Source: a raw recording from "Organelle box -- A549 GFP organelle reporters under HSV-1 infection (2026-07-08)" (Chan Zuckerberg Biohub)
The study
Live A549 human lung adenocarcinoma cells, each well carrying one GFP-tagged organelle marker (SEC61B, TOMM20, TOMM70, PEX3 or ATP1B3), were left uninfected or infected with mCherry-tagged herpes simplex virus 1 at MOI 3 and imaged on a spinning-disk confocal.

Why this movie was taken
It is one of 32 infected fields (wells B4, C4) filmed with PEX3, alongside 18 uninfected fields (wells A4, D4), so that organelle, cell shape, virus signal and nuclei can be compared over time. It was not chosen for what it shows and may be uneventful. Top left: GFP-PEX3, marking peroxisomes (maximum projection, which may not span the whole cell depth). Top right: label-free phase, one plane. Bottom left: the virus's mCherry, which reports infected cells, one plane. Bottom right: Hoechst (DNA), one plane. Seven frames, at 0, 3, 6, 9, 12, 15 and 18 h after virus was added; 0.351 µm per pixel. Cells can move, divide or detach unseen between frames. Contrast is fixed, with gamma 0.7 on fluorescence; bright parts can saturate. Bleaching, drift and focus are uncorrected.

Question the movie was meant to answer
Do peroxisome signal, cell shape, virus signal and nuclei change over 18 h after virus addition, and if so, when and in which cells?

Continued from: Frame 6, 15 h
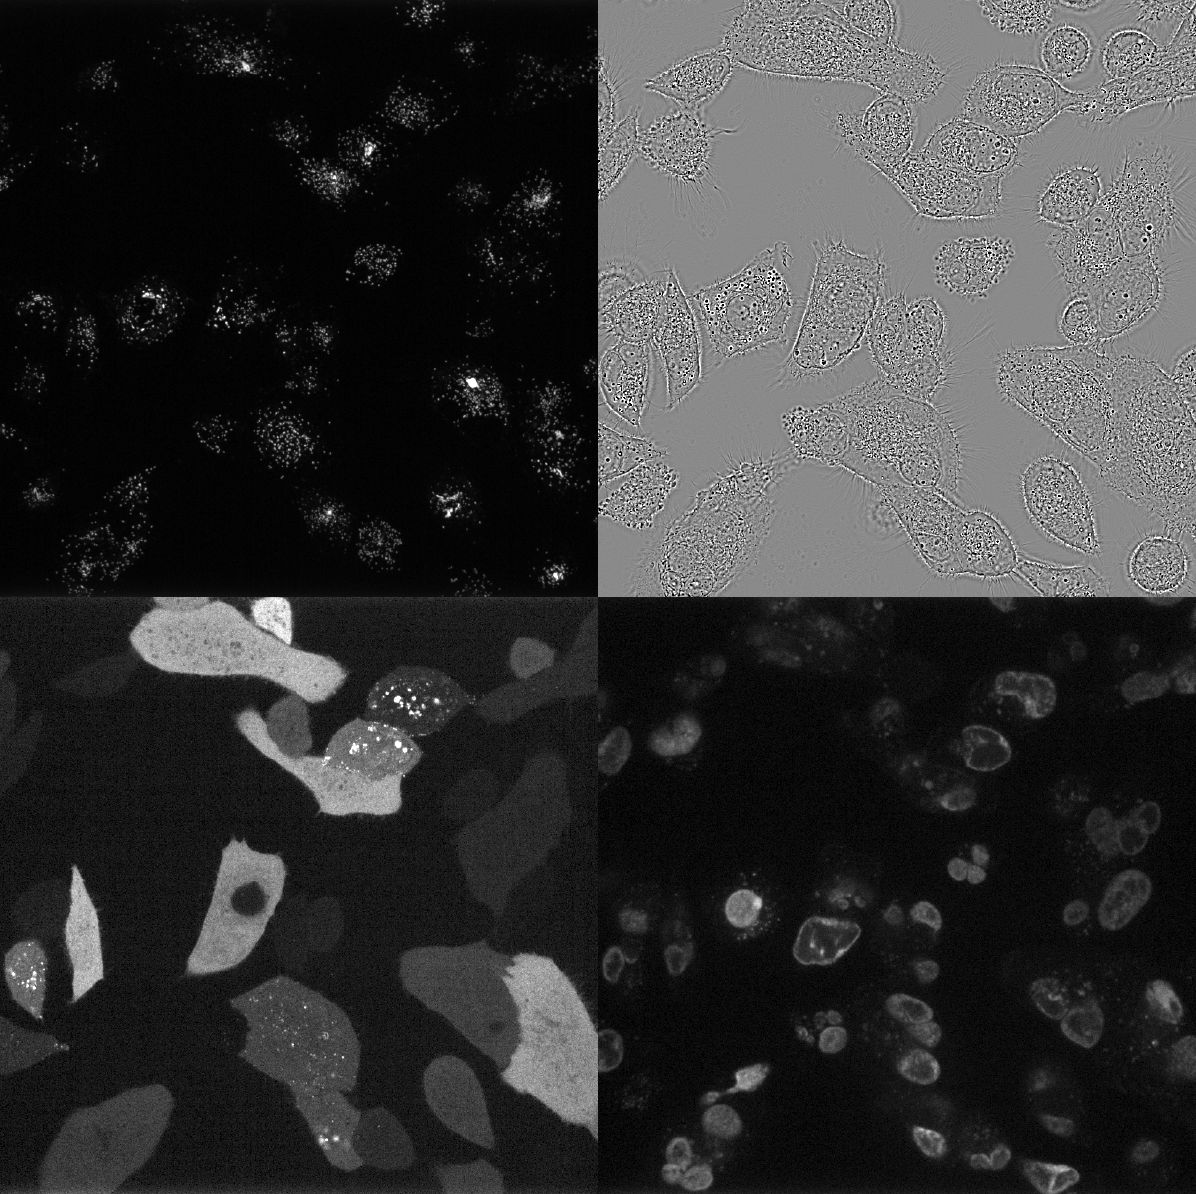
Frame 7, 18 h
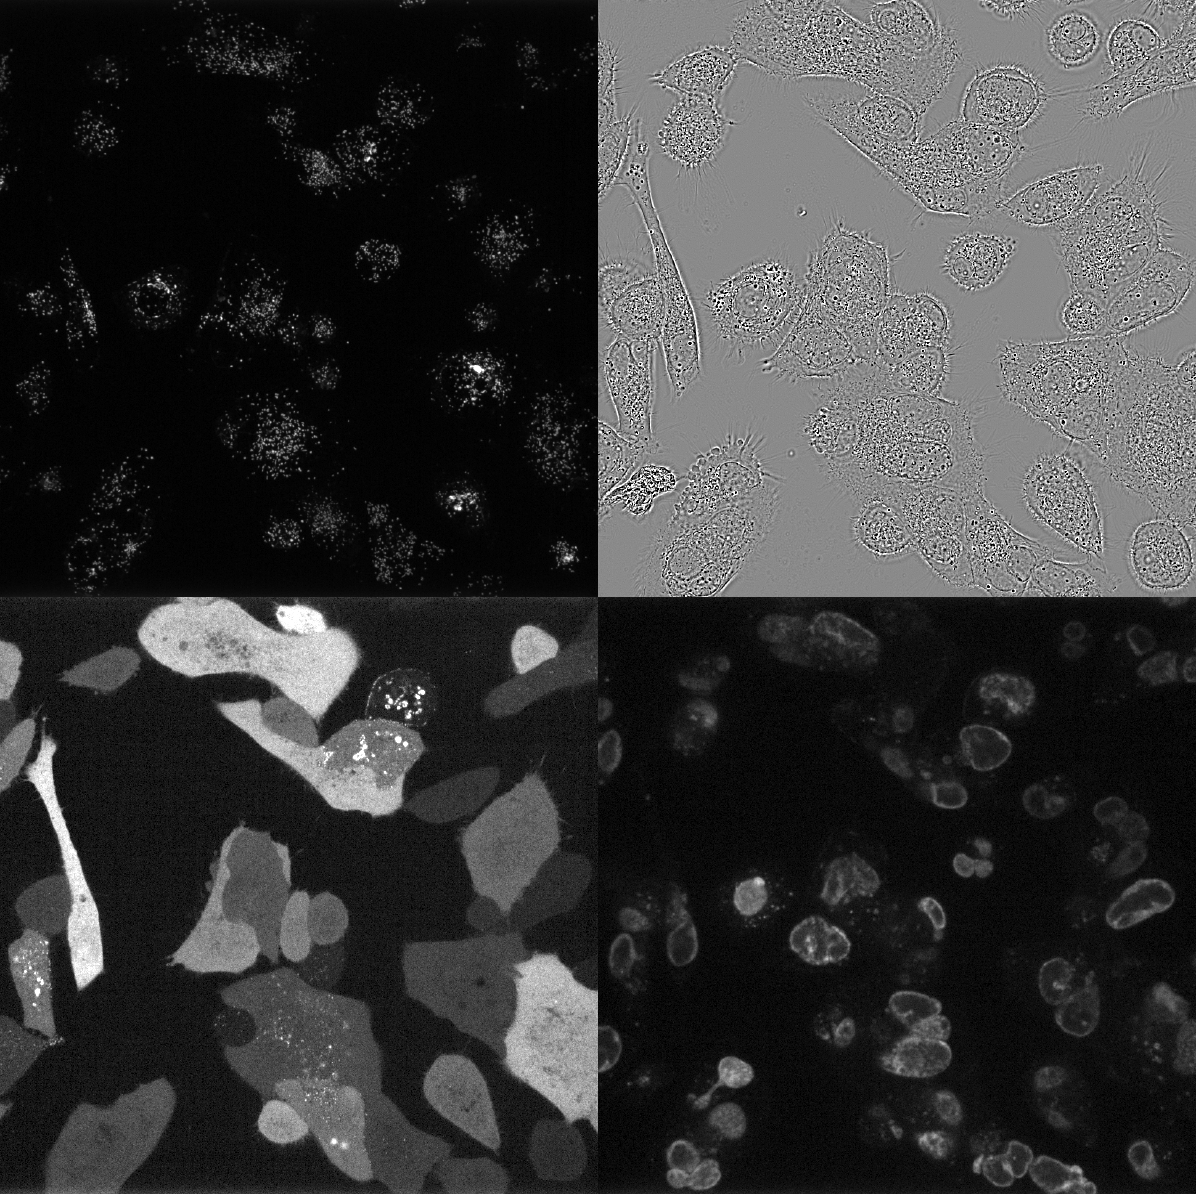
Viral gene expression now reaches nearly every cell: roughly 40 carry mCherry, and late starters such as the pair beside the central cell have brightened sharply, by delayed expression or secondary spread. Chromatin rims around dark interiors now appear in more positive cells, consistent with expanding replication compartments. The divided cell with a fragmented nucleus has become weakly positive, with a few puncta, while its sister and the granular cell stay mCherry-negative.

The central cell's hole has given way to a cell-shaped area, dimmer than the central cell and with its own chromatin, favouring an overlapping or formerly engulfed cell over a vacuole.

Cell fates diverge. One bright cell has roughly doubled in length, from about 47 to 90 µm, its peroxisomes strung along its axis. The upper puncta-rich cell has rounded and lost much of its diffuse mCherry, leaving large bodies and a dotted outline; leakage, redistribution or focal plane could explain this. One apparently negative cell near the negative sister has shrunk and probably is dying. Gaps have stopped widening, as some infected cells re-spread into them.

Peroxisome clumps have loosened in several cells, including the long upper cell, but persist in others. Puncta survive even in strongly positive cells, and PEX3 signal has held steady since 15 h at under half its starting level, so peroxisomes are not eliminated by 18 h.

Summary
HSV-1 delivers its genome to the nucleus, where viral transcription and replication displace host chromatin to the rim (PMC6832731). Here mCherry reports viral gene expression, and GFP-PEX3 shows the peroxisomes that handle lipid oxidation and peroxide.

At 0 h the A549 cells formed a nearly continuous sheet, including two mitotic cells and many already lobed nuclei. By 6 h several cells had retracted and gaps had opened, with no mCherry yet detectable. At 9 h about nine cells were weakly positive, and some had chromatin drawn to the nuclear rim, probably around viral replication compartments. Positive cells rose to about 20 at 12 h, 30 at 15 h and 40 at 18 h, at very different levels. That stagger fits uneven dose and timing, with secondary spread also possible.

Cell-free area grew from about 4% at 6 h to 30% at 15 h and then stopped growing; some cells re-spread and one elongated to about 90 µm, so cell shape did not follow a single path. Peroxisomes remained mostly separate puncta, even in strongly positive cells, but total PEX3 signal more than halved, mainly between 6 and 12 h.

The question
The movie, read against three uninfected fields (two wells) and two other infected fields, answers most of it. The virus signal is absent at 6 h, present at 9 h and in nearly all cells by 18 h. Chromatin rims appear from 9 h in positive cells and spread to more. Hoechst dims in uninfected cells too, but more here (about 65% against 45%), so bleaching explains part; chromatin displacement or nuclei leaving the focal plane could add the rest. Cell shape changes by 6 h. Gaps opened in all three infected fields and closed or stayed closed in the uninfected ones, so retraction goes with infection, although reporter-negative cells retract too.

PEX3 signal fell 52 to 58% in the three infected fields; in the uninfected ones it ranged from a 17% fall to a 46% rise as cells multiplied, a 20 to 33% fall per nucleus. Individual puncta dim in both, probably by bleaching, but detected puncta fall after 6 h only in infected fields. The loss does not clearly follow mCherry level from cell to cell in this field. Fewer peroxisomes, less PEX3 under host shutoff (known for HSV-1, PMC7925104), and taller cells with peroxisomes outside the projection remain possible. Full z-stacks with endogenous PEX14 staining would separate them.

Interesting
1. The reporter takes two forms. Most bright cells stay diffuse, while at least four, including two neighbours, build large mCherry bodies by 15 h, and one has lost much of its diffuse signal by 18 h. These could be viral assemblies, endolysosomes or a late leaky state. The pattern is clear, and other infected fields show it, but its meaning is not. Capsid and LAMP1 staining, a membrane-integrity dye and z-stacks would test it.

2. A few cells stay mCherry-negative among bright neighbours at 18 h, including the cell with Hoechst-positive specks and a small cell with a three-part nucleus. They may have escaped entry or silenced the viral genome; one daughter of a late division turned weakly positive only at 18 h, so some may simply be slow. I am fairly sure they are negative, but not why. Viral genome FISH with ICP4 staining would separate these.

3. An intense PEX3 clump, probably in one cell, is present at 0 h and persists to 18 h, so its origin probably precedes infection; uninfected fields also contain bright clumps. High PEX3 expression clusters peroxisomes in yeast and fruit fly (PMC12238565). Confidence is moderate; endogenous PEX14 staining across PEX3 levels in uninfected cells would test it.

